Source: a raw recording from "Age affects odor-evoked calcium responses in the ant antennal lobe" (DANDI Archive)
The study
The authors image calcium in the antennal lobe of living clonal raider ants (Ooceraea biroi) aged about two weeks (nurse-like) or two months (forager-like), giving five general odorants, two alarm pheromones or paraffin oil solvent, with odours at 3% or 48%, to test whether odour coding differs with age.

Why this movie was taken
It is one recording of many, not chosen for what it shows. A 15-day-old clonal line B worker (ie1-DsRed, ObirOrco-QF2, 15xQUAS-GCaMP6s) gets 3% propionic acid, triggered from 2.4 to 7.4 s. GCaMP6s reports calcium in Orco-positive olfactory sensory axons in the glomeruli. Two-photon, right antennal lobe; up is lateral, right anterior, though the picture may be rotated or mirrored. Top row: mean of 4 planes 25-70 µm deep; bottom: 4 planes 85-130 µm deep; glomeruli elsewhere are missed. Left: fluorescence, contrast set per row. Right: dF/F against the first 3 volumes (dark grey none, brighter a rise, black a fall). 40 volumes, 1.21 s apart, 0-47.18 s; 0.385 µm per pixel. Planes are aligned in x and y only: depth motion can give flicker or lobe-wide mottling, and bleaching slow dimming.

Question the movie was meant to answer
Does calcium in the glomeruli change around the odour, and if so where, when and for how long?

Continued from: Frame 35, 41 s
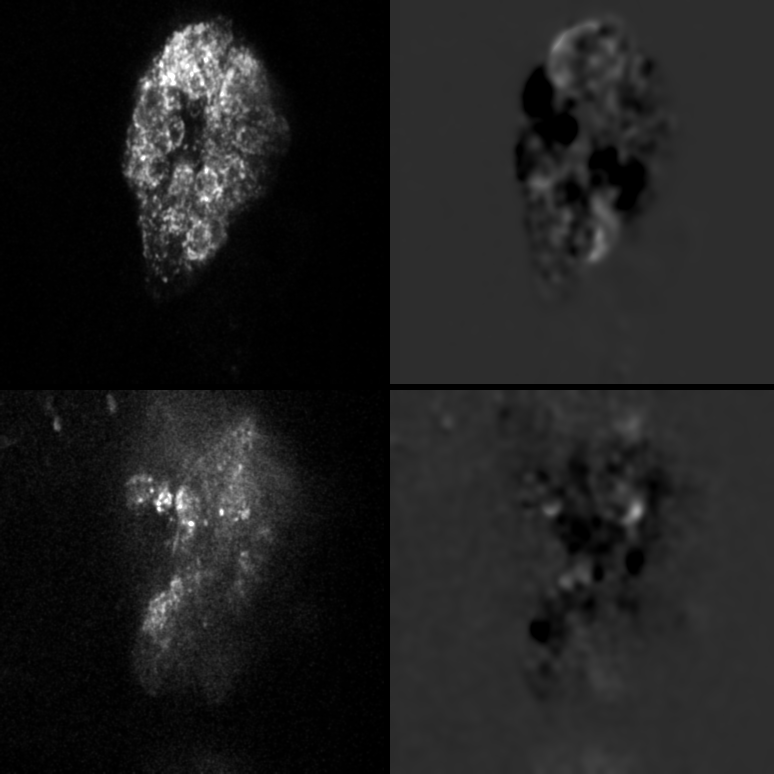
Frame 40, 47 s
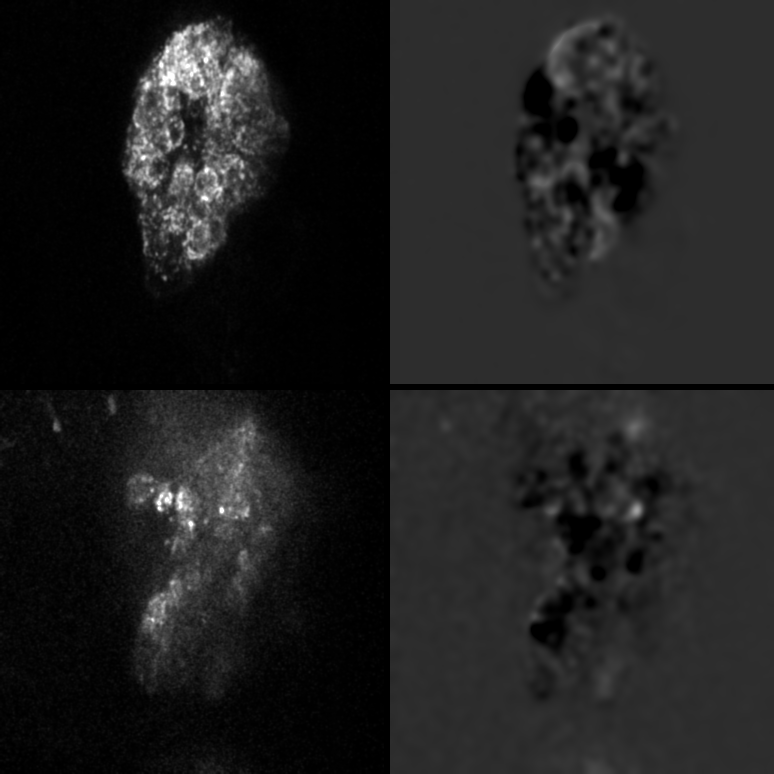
The sensory axons end the recording partly recovered, 34 to 40 s after the trigger ended, with the lobe near one depth and small residual drift. The shallow signal is about 8% below its level early in the odour: one flank is within about 8%, and the slower flank is still 16 to 19% down. The deep lobe remains about 10% down, so its recovery, if any, is slight; bleaching may supply part of what remains.

Glomerular rings beside the shallow core remain sharp. The crescent of rise on one ring flickers and ends weaker, without filling its glomerulus, as small displacements of bright terminals would produce. In the deep lobe the compact fall spreads back along its cluster, and the faint central rise beside it largely fades by 47 s, so that rise was probably positional. The compact spot stays about twice its starting brightness at either depth.

Across the movie no sampled glomerulus brightens as a unit with the odour. The main change is the opposite: from about 7 s many Orco axon terminals lose signal together, stay low for some 15 s, then recover at different rates. Suppressed spontaneous firing or presynaptic inhibition are the likeliest causes. Unsampled glomeruli remain untested.

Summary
Orco-positive sensory neurons carry odour information from the antenna to the glomeruli, and GCaMP6s reports calcium in their axon terminals, the input to the lobe. At 0 s the terminals fill a shallow lobe around an unlabelled core and form a few bright deep clusters. The lobe steps in depth at 2 s, leaving arches and crescents in dF/F that persist because the baseline mixes both depths. Through the odour (2.4-7.4 s) no glomerulus brightens as a unit. From about 7 s the signal falls across the lobe, to about 21% down in the shallow planes and 14% in the deep planes by 13 s, while glomerular outlines stay put. At 17 s the lobe returns near its starting depth and whole glomeruli are still dark there. Recovery starts on one flank at about 24 s; at 35 s, back at that depth, the shallow loss has halved to about 10%. The other flank stays nearly 20% down. Brief movements at 19 and 28-29 s, and steps at 34-35 and 39-40 s, redraw the fine pattern. A compact deep spot brightens from 6 s, exceeds three times its starting level by 12 s and slowly declines to about twice.

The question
Calcium does change around the odour, but mainly downward. Many shallow glomeruli on both flanks, and the deep lobe less strongly, dim from about 7 s, reach a low at 13-19 s and partly recover by 47 s. The fall develops at a steady depth (2-16 s) and is confirmed at the starting depth (17-27 and 35-39 s), so motion does not explain it; its delay and partial reversal argue against bleaching alone. A second 3% propionic acid recording from this ant shows a similar fall with a similar map, and two other ants given the same odour lose about 17-20% in the shallow planes. This ant given 3% ethylpyrazine shows no such fall but a strong deep rise, and another ant given an alarm pheromone shows only a slow decline with a deep rise. The fall is therefore probably linked to propionic acid, although no solvent recording was compared. No sampled glomerulus shows a convincing odour-locked rise; the arch beside the core follows lobe position. Unsampled glomeruli remain untested.

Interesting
1. Propionic acid seems to suppress many Orco axons together (moderate confidence). In flies some odours silence constitutive receptor activity and lower glomerular GCaMP signal [PMC5676773]. Alternatively, acid-sensing neurons without this reporter may drive interneurons that inhibit the terminals through GABA-B receptors, as between fly glomeruli [PMC6416470]. Acidification dimming GCaMP is a third possibility. Solvent trials, antennal recordings, GABA-B blockers and a pH sensor would separate these.

2. The glomeruli recover unequally: one flank mostly returns while the other stays low. Receptor-specific or interneuron-specific inhibition could cause this (low confidence). Longer recordings with a calcium-insensitive label would separate lasting inhibition from bleaching.

3. The compact deep spot, about 5 µm across, brightens at a steady depth and stays bright at both depths, whereas a bright point beside it switches with depth. It is probably a sustained calcium rise in a varicosity or small axon group (moderate confidence). In this ant's other propionic acid recording the matching place is already bright and does not respond, so a link to the odour is doubtful. Repeated trials in known order would test it.

4. Several glomeruli have bright rims and dimmer centres. Sensory terminals may occupy the outer layer, as in honeybee glomeruli, whose cores lack them [PMC3807565]. Co-staining Orco axons with projection neurons would test it.

